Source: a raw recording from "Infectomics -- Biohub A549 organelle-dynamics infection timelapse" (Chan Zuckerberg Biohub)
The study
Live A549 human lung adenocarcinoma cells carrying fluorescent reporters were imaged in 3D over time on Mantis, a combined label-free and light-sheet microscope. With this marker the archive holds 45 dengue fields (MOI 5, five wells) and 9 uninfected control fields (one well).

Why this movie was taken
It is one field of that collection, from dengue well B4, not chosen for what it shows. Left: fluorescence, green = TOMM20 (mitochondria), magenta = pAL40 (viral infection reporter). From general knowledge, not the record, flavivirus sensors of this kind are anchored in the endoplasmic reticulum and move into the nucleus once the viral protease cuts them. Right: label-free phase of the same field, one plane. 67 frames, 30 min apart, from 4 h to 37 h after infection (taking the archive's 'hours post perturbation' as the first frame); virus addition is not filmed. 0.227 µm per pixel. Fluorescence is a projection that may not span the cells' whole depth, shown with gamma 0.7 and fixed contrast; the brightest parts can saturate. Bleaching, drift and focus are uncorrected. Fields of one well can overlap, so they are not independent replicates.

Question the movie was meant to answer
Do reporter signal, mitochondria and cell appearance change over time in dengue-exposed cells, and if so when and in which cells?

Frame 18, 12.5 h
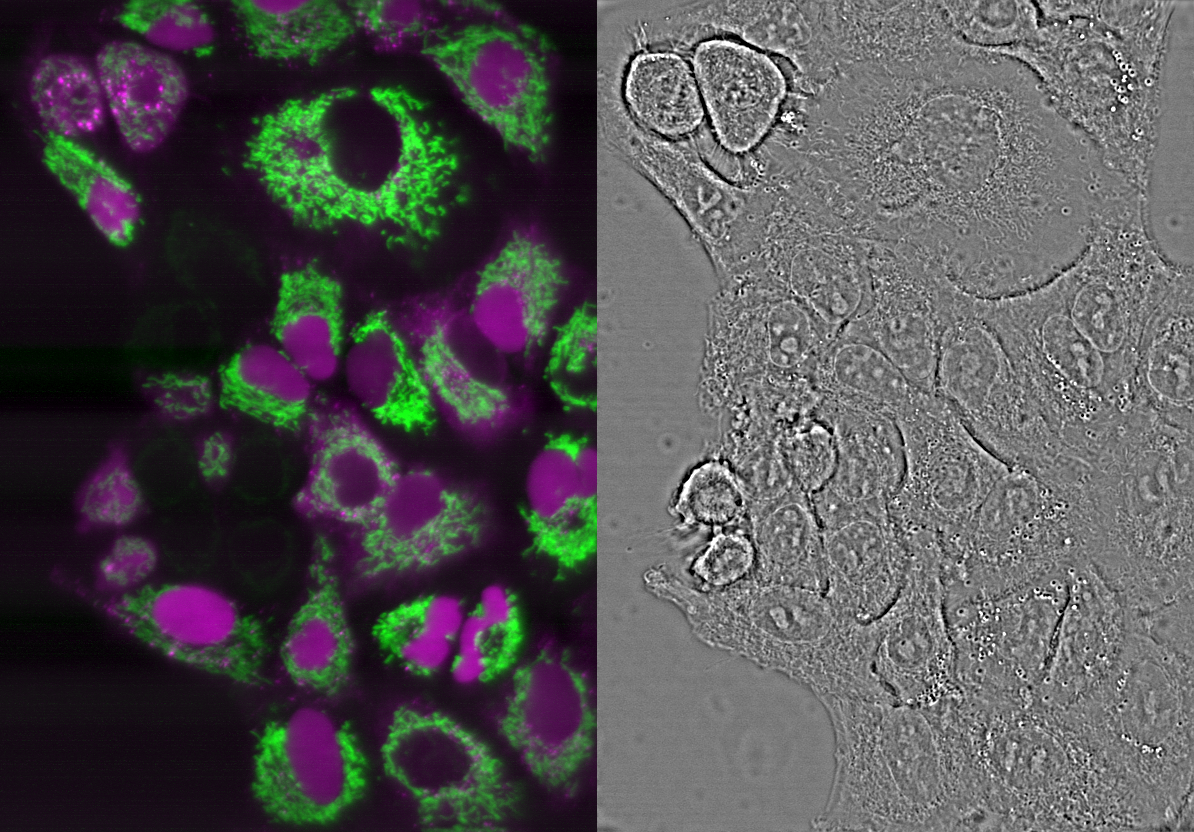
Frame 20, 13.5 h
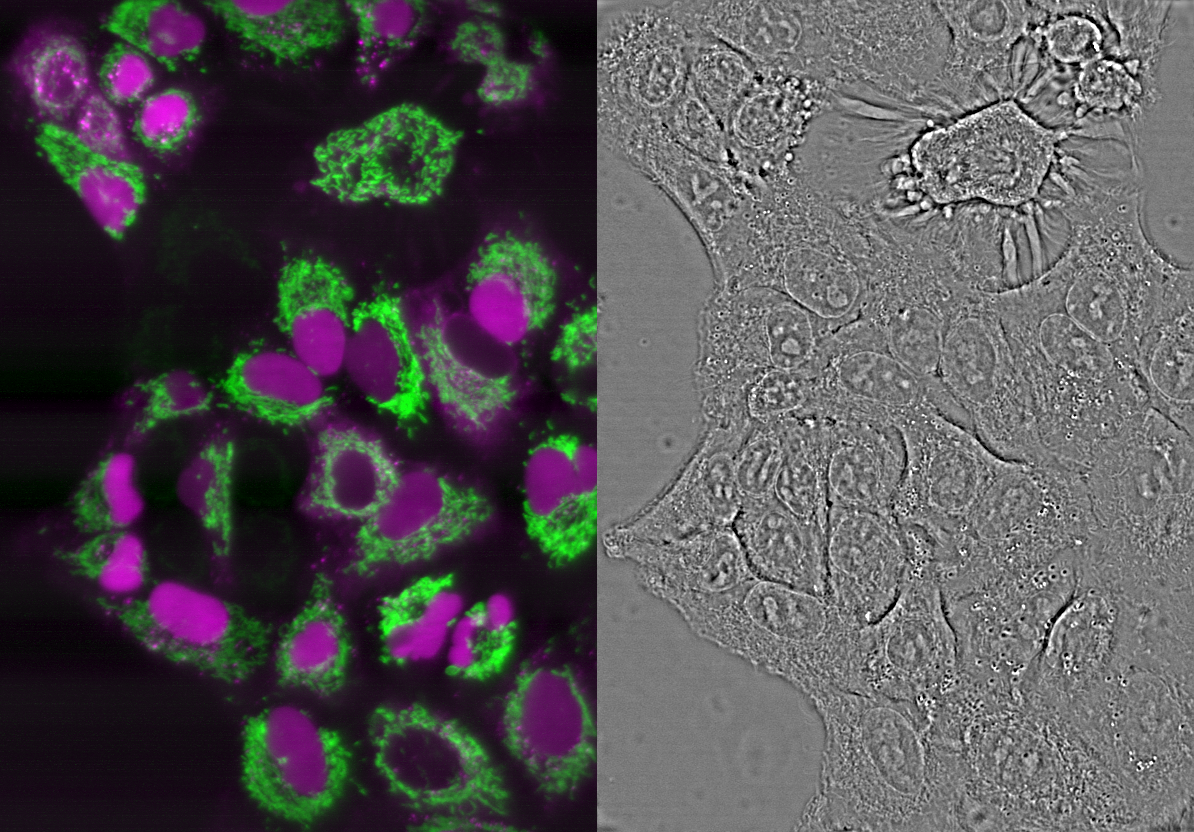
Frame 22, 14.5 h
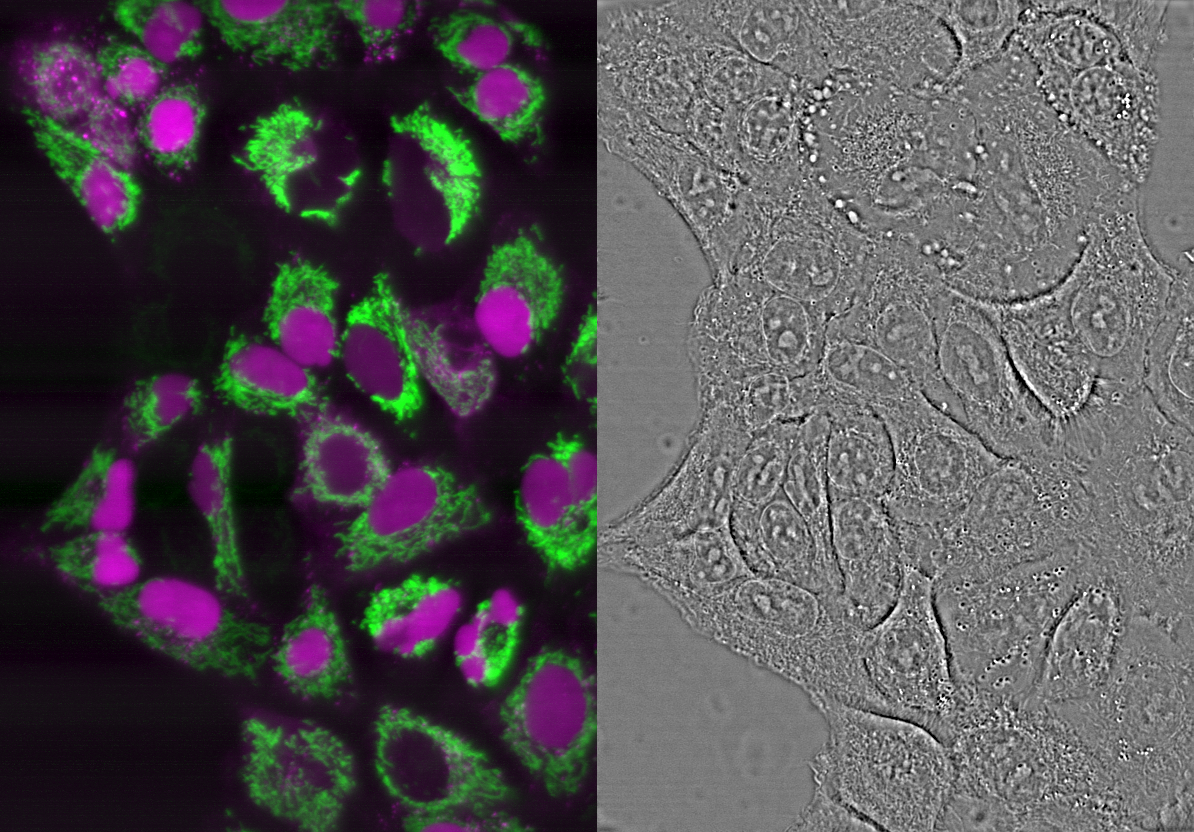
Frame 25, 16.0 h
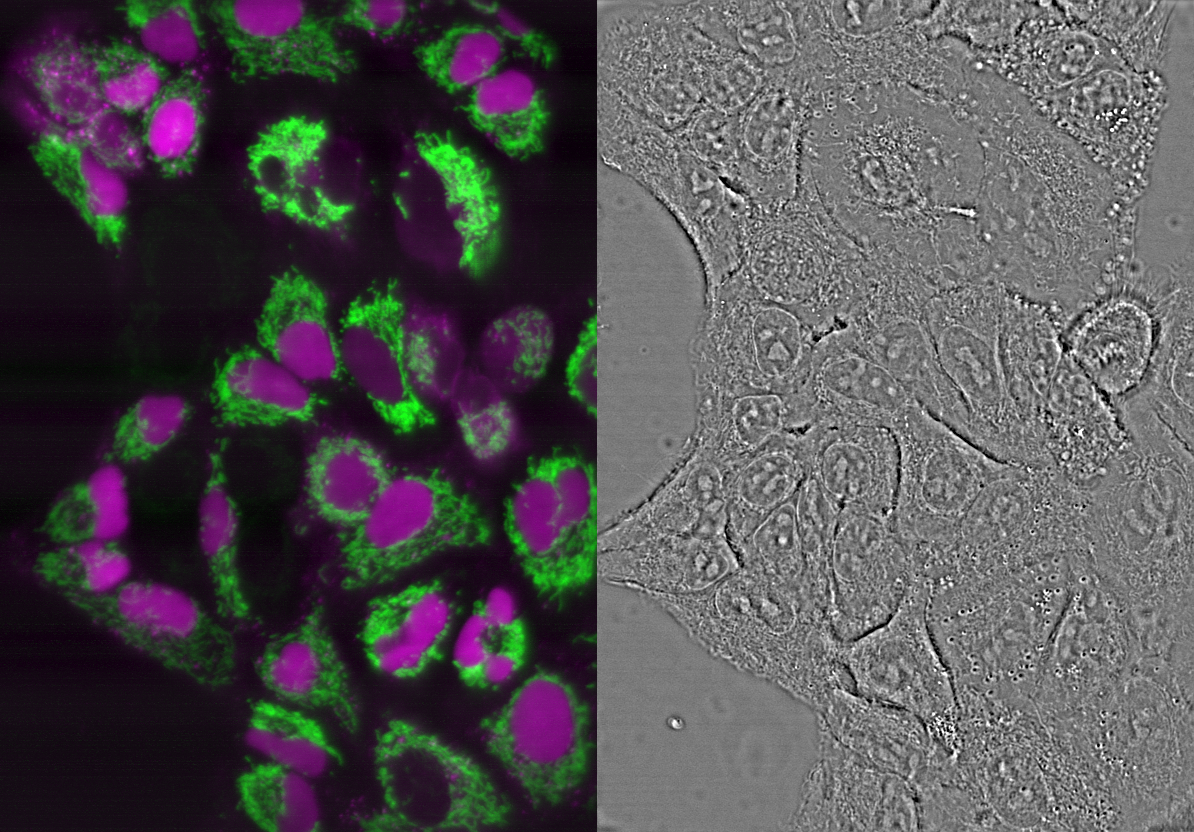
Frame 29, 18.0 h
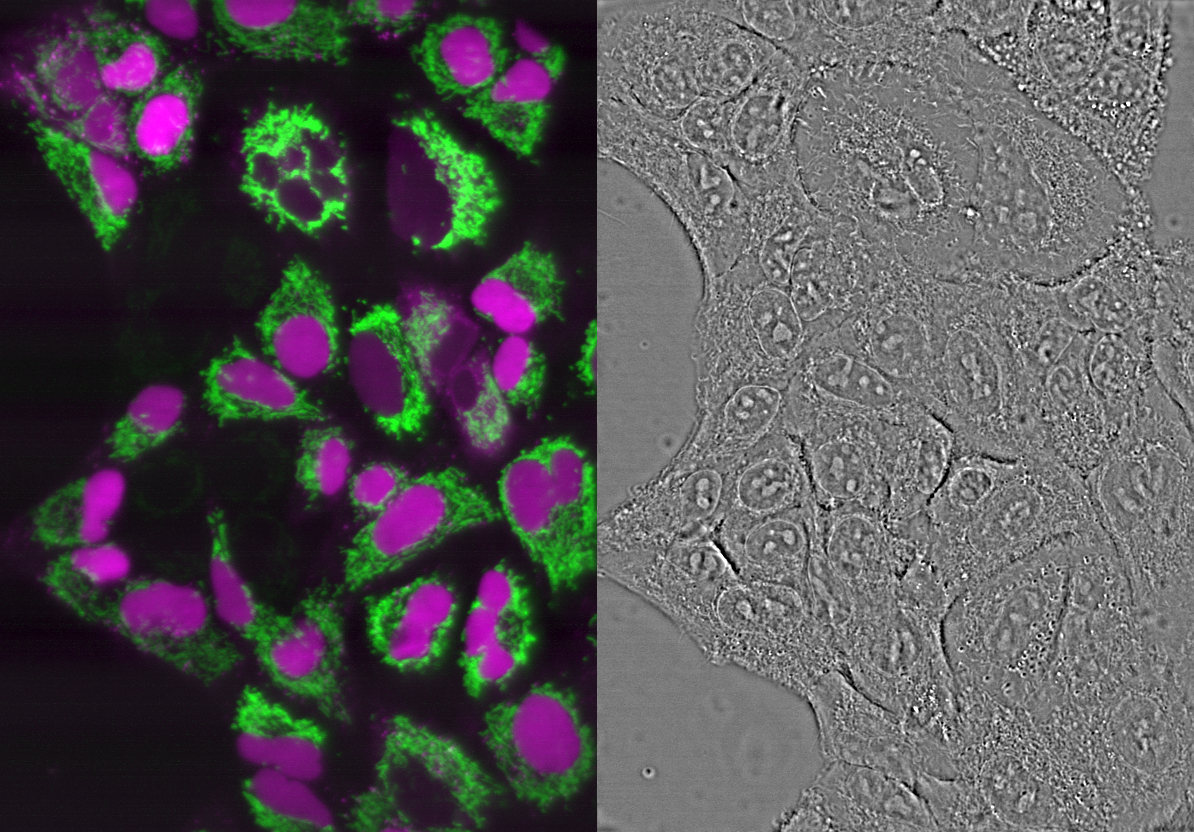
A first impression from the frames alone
In three sister pairs, the daughter with the misshapen nucleus dies first. Seen: the giant cell's multi-lobed daughter is blebbing by 35.0 h while its single-nucleus sister survives to 37 h. The daughter with the dumbbell nucleus, whose pAL40 pool looks almost split in two at 12.5-14 h, dies by about 35.5-36 h while its vacuolated sister survives. The lobed left-edge daughter rounds and blebs by 28.0 h, and its sister follows only by 32.0 h. The notes treated the giant pair alone. Sisters share reporter level, birth time and probably viral dose, so this is a partly controlled comparison. Inference: missegregation or nuclear deformation at a division during infection lowers the threshold for death, through p53, envelope rupture or cGAS. Three pairs, with nuclear shape not scored blind, is weak evidence.

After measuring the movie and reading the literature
Nuclear shape does not reliably predict sister death
In this dengue movie two daughter cells with oddly shaped nuclei clearly died before their sisters, but across 18 sister pairs from five wells the more misshapen daughter died first in only 10, close to chance, although a bias limited to extreme shapes cannot be excluded.

The control the claim needs, sister pairs in uninfected cells, could not be run: in the one uninfected field opened, nuclei are unfilled by the reporter and deaths are few. The test that could be run, sister pairs in more dengue wells, came out close to chance.

The first reader saw three sister pairs in which the daughter with the misshapen nucleus died first, and proposed that a faulty division lowers the threshold for death. The deaths are real in 3 of 3: the giant cell's multi-lobed daughter blebs at 35.0 h and the dumbbell daughter at 35.5 h, each with a sister alive at 37 h; the left-edge daughters die at 28.0 and 32.0 h. The shape contrast is clear in 2 of 3 (solidity 0.79 vs 0.89, 0.74 vs 0.90) and marginal in the left-edge pair, where both nuclei are dented and measures disagree.

I then collected every pair I could score with a clear order of death, in this field and one from each of the four other dengue wells: 18. The more misshapen daughter died first in 10 of 18 by solidity (interval 31-78%) and 11 of 18 by form factor; in 8 of 15 without the proposed pairs; and in 5 of 11 in the other wells. Two outline methods and three time windows agree.

Some measurements lean the other way. This movie alone gives 5 of 7 and 6 of 7. The 5 pairs with the largest form-factor gaps all fit, 3 of them outside the original trio, though a poorly outlined pair goes against them and two are elongated rather than lobed. Across pairs, daughters that died had slightly lower solidity than the others (0.941 vs 0.955), in a non-exhaustive sample of survivors. A modest or extreme-only effect is therefore not excluded.

One counterexample is plain. In well B2 both daughters start lobed; one rounds up and dies near frame 57-58, while the persistently lobed sister is alive at the last frame.

Mechanism is untested: there is no DNA, p53, cGAS or envelope-rupture readout. The dumbbell nucleus is a smooth bar just after division and wraps a zone ringed by mitochondria half an hour later, so its shape need not mean missegregation. Projection could blur small differences, but not the two large ones or the deaths seen in phase.

No paper accompanies the record. The nearest opened is PMC5180086, where Zika causes abnormal mitoses and progeny death in neural progenitors. Nothing new is established here.

Verdict: real anecdotes; the rule is not supported in the 18 pairs counted.

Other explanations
1. Nuclear deformation or missegregation lowers the death threshold in general (about 7%). Against: 10/18, 5/11 elsewhere. No DNA, p53, cGAS or rupture reporter, so the mechanism cannot be tested.
2. Only extreme deformation, elongation or an unequal polyploid division advances death (about 12%). For: form-factor gap above 0.1, 5/5; solidity gap above 0.04, 3/4. Against: the multi-lobed survivor of; post-hoc cut-offs; two to three of these pairs suggested the idea.
3. Cell stress or shrinkage changes nuclear shape before death (about 3%). Possible for the left-edge cell, already retracted in phase at frame 38; unlikely for pairs 1 and 2, deformed about 18-23 h before death.
On the origin of the shape, a separate question: a juxtanuclear zone ringed by mitochondria may indent the nucleus. The lower pair's nucleus is a smooth bar at frame 17 and wraps such a zone at frame 18, and lobes appear and disappear between divisions. This does not exclude missegregation.
Between cells, daughters that died had lower median solidity than those not seen to die (0.941 vs 0.955, p=0.008, 64 daughters; below 0.92, 8 of 13 died, 14 of 51 above, p=0.046). This goes against my reading, but the survivor set was not exhaustive (lobed pair S2 unscored), daughters are not independent, and it is not reproduced reliably within pairs.

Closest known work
Nearest opened: PMC5180086 (passages read). Zika in human neural progenitors causes multipolar spindles, lagging chromosomes, micronuclei and death of progeny, by live imaging against mock. Same: flavivirus, aberrant division, progeny death. Differs: Zika, neural progenitors, DNA label; no sister order of death by nuclear shape in the passages read.
PMC6299096 (passages read): sister apoptosis times correlate (about 0.64) in cisplatin-treated HCT116. Same: sister lineages. Differs: drug, no virus, no nuclear shape.
Search openings only: PMC6721694 (multipolar divisions of polyploid cancer cells under heat), PMC10766649 (flaviviruses rearrange the cytoskeleton through SUN2), PMC9640912 (live dengue protease reporter).
Left as new: nothing established; the sister comparison by shape in dengue was not found in print, but its result here is null.

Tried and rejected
Automatic pairing of new tracks gave many false pairs, so lineages were set by eye from labelled sheets and strips. A check failed on an array-size error; rerun as a check. Outlines for M8 and T5 are poor, Q1's track changes after a neighbour merges, S4's lineage is likely but not certain; all four are dropped in the sensitivity count. The giant's early outline is partial, though its lobes are plain by eye. Pairs were chosen for order of death and shape then scored by software, but I had seen the nuclei, so it was not blind. Tests not run: the other 40 dengue fields, and uninfected sister pairs.
Imaging artefacts: a projection can hide or merge lobes, and touching nuclei or overlying mitochondria alter outlines, so small solidity differences are unreliable; the large ones in pairs 1 and 2 persist for many frames and cannot come from this. The blebbing deaths are seen in the separate phase plane. No repeated frames. A check was aimed at the wrong movie; it shows an undivided large cell with one round nucleus dying by frame 54.

